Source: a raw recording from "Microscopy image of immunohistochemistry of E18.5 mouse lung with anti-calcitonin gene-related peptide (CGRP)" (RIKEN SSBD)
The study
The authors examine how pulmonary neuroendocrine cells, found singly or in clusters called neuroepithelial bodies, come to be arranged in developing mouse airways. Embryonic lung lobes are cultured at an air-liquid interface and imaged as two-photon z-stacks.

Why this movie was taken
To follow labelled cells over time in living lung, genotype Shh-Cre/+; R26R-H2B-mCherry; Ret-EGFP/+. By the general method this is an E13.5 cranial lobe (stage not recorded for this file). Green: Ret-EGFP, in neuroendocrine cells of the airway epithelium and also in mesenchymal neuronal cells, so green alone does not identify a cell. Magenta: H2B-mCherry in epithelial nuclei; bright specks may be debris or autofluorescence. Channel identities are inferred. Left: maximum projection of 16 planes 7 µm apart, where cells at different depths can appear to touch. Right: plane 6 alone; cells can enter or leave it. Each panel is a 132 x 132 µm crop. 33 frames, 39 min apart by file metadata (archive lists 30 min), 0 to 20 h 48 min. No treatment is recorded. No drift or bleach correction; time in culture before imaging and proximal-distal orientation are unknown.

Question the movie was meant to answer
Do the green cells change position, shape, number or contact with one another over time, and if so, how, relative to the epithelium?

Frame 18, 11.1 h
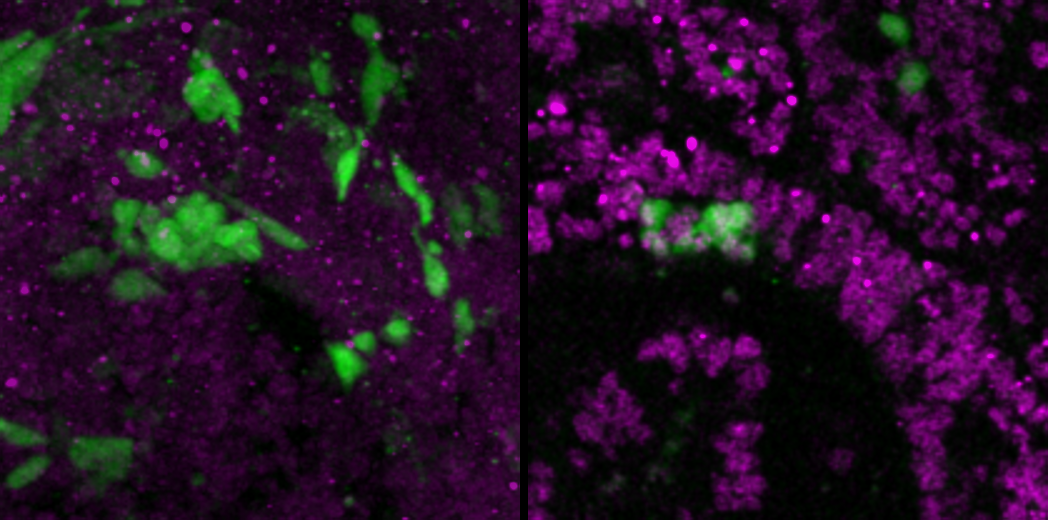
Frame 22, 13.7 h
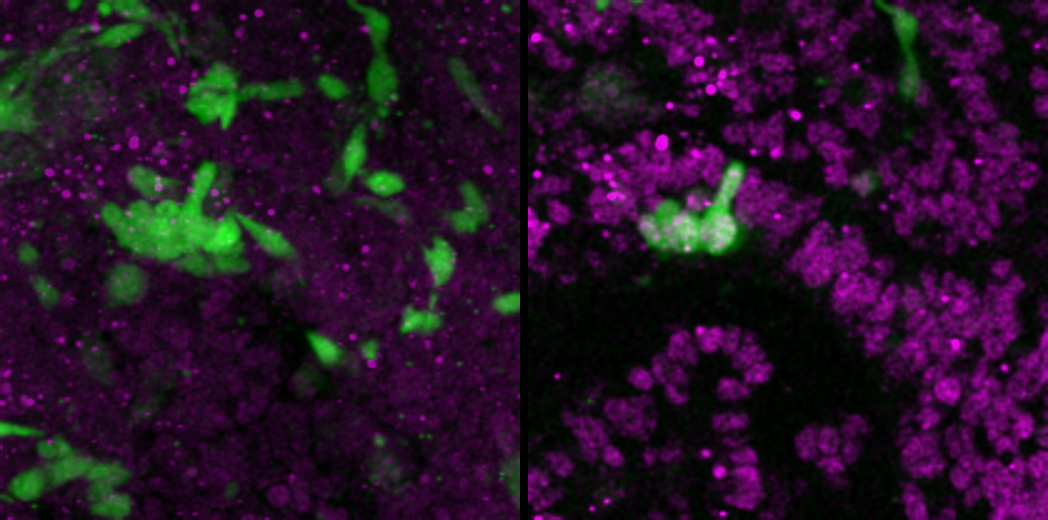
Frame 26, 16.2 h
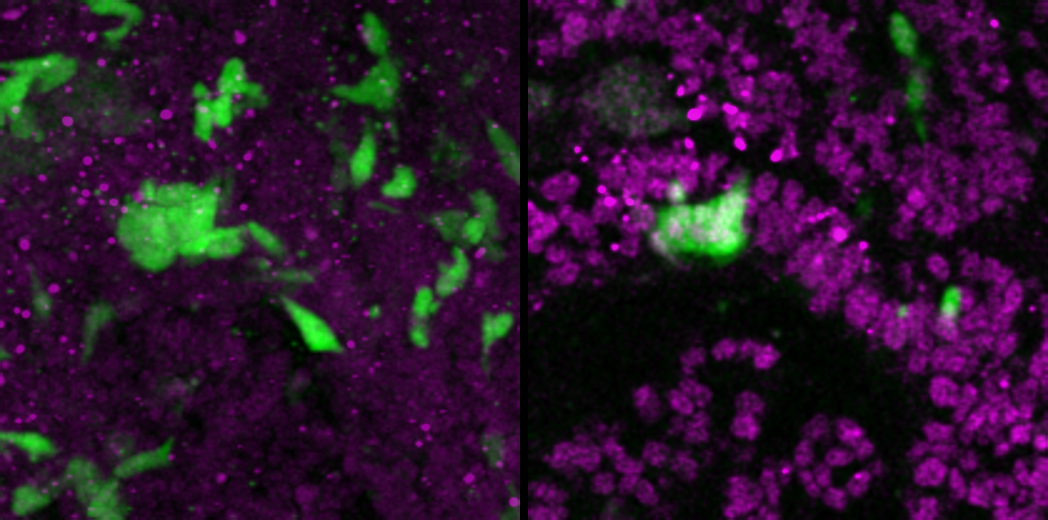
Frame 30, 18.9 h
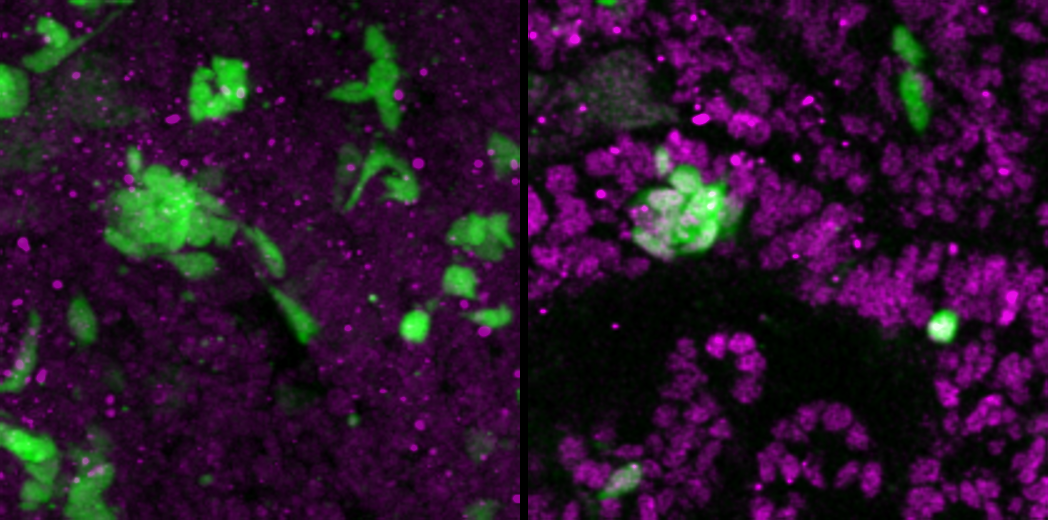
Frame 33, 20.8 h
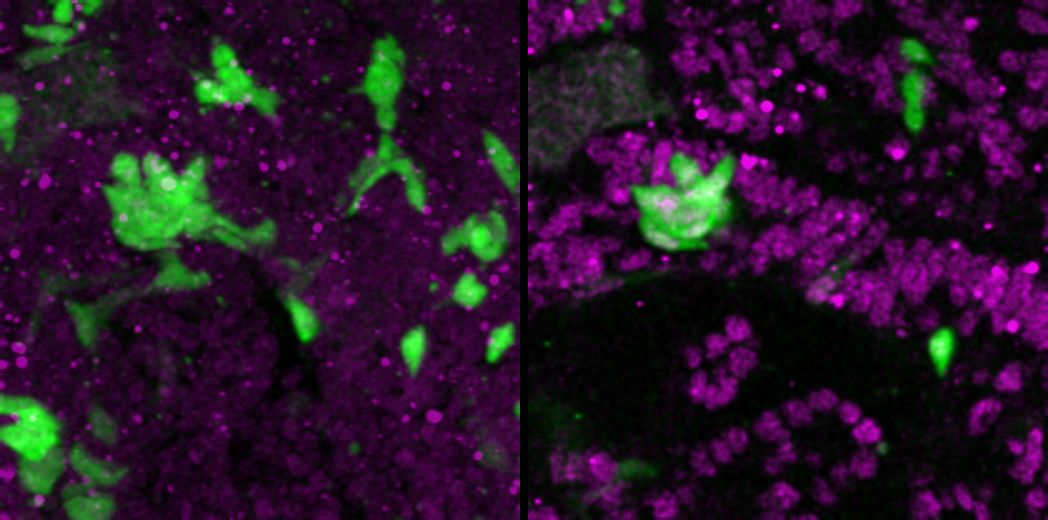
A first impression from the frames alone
A lone Ret-EGFP epithelial cell rounds at the basal margin and moves into the nucleus-poor gap. Seen: the cell is elongated from 15.6 to 18.2 h, round and very bright at the margin at 18.9-19.5 h, then teardrop-shaped within the gap at 20.8 h. Its mCherry is clear at 19.5 h but not afterwards, and no division follows. Inference: possible basal delamination of a Ret-positive cell, crawling beneath the epithelium, or basal extrusion of a stressed cell. A Ret-positive epithelial cell entering mesenchyme would be unexpected and would blur the distinction from mesenchymal neuronal cells.

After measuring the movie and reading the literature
Lone lung cell shifts along airway's outer edge
In one thin image slice, a single green airway cell rounds up and loses its neighbours at the lung lining's outer edge, but tissue over a wide area leaves that slice at the same time, so it has not been shown to leave the lining.

This is one cell in one movie, and the tests that would decide whether it left the epithelium, adjacent z-planes and a basement-membrane stain, are not available. No exit is shown.

Solitary neuroendocrine cells of the developing airway migrate before gathering into neuroepithelial bodies. Here a green, mCherry-positive cell in plane 6 is elongated in 5 of 5 frames from 15.6 to 18.2 h, round in 3 of 3 from 18.9 to 20.2 h, and teardrop-shaped at 20.8 h. The sequence is real, but part of the body lay outside plane 6 in some early frames, and a probably identical object had rounded before. Its mCherry is strong when round and only weakly positive at the end.

Its isolation is also real within that plane. Contact with nuclei falls from 85% of its rim to 2-8%, and it moves 5.6 um, or 7.5 um relative to the cluster, while the nuclear edge just above it stays put. None of 25 early mCherry-positive object-frames was as isolated or farther than 4.3 um from nuclei, although 6 of 25 had less than half their rim in contact. These measurements favour some true separation.

Against an exit, the change is much wider than the cell. Two neighbouring tiles lose 42% and 38% of their area as nuclei, the two largest losses among 750 three-frame tile changes. One other green, mCherry-positive object across the field loses contact and magenta in the same interval. Both fit tissue sliding or tilting through the optical section. Real retraction of neighbouring epithelium would look similar. Projected magenta beneath the cell holds at 46-51, but I no longer treat that as strong: most pixels empty in plane 6 have projected signal anyway. Single-plane display could therefore have produced much of the apparent move into the gap, and the 16-plane projection cannot exclude this.

Seen: shape change, loss of in-plane contact, small displacement. Untested: cause, crawling, attachment, the identity of the gap as mesenchyme.

The source paper could not be opened. The nearest text I opened, its group's review, says that solitary cells expand and contract and remain attached to the basal membrane while extending processes (PMC7774893). That is the ordinary reading and my preferred one, about 65%. A true delamination, about 10%, is all that would be new. The authors' full z-stack at these five frames would settle it.

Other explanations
1. True basal delamination into mesenchyme (about 12%). For: contact below all 25 early object-frames, 5.6-7.5 um displacement with the band edge above fixed, pointed shape. Against: simultaneous tissue-wide loss from the plane and one other cell losing contact; movement below one cell diameter; movie ends. Not excluded.
2. Real local reshaping: neighbouring epithelium retracts in three dimensions, exposing a cell that stays on the basal face (about 10%). For: same nuclear loss. Against: nothing decisive; without z it cannot be separated from a section shift.
3. Basal extrusion of a stressed or dying cell (about 5%). For: rounding, brightening, falling mCherry. Against: area steady at 51-55 um2, no fragments seen, pointed process regained at 20.8 h.
4. Identity switch to another cell (about 5%). For: falling mCherry. Against: steps of 1-3 um from frame 29 to 33 and one continuous object in the projection.
5. Rounding for mitosis (about 3%). Against: no second cell by 20.8 h.

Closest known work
Nearest opened: PMC7774893 (review). Same: solitary PNECs in live lung lobes, protrusion and contraction, migration on the basal membrane. Differs: it reports retained attachment, which this movie cannot test. Left as new: only the unproved possibility that one cell loses attachment.
PMC4597318 (Kuo and Krasnow 2015, slithering): not openable; known through that review.
PMC9984344 (passages read): cites both studies; says NE cells migrate; no exit from epithelium in the passages read.
PMC11269303 and PMC2628879 (search openings only): pancreatic endocrine delamination; different organ.
PMC10482390 (search opening only): basal extrusion of Xenopus multiciliated cells; different cell type.

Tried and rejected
Projected magenta as proof that neighbouring nuclei stayed nearby: downgraded. The projection still has signal over most plane-6-empty pixels, and correlation with plane 6 is only 0.22 at frame 33. Elsewhere, 90-px boxes emptying in plane 6 kept projected magenta in most cases whatever the cause (13 overlapping boxes).
The comparison with the early nucleus-free wedge (0.5-6) shows only that the projection can be dark.
Whole-frame in-plane drift as sole cause: rejected; single-step shifts are at most about 5 px and the offset relative to the cluster still grows.
Duplicate or spliced frames: none; consecutive frames differ by a mean of 13-19.
Pure green bleed-through: disfavoured by the mCherry-poor green tail, but not by the crowded control cells.
Projection aspect ratios at frames 25-26 and 29 are unreliable, because the threshold split the two-lobed cell. The column band edge failed at frames 25-29 where nuclei fill the column.

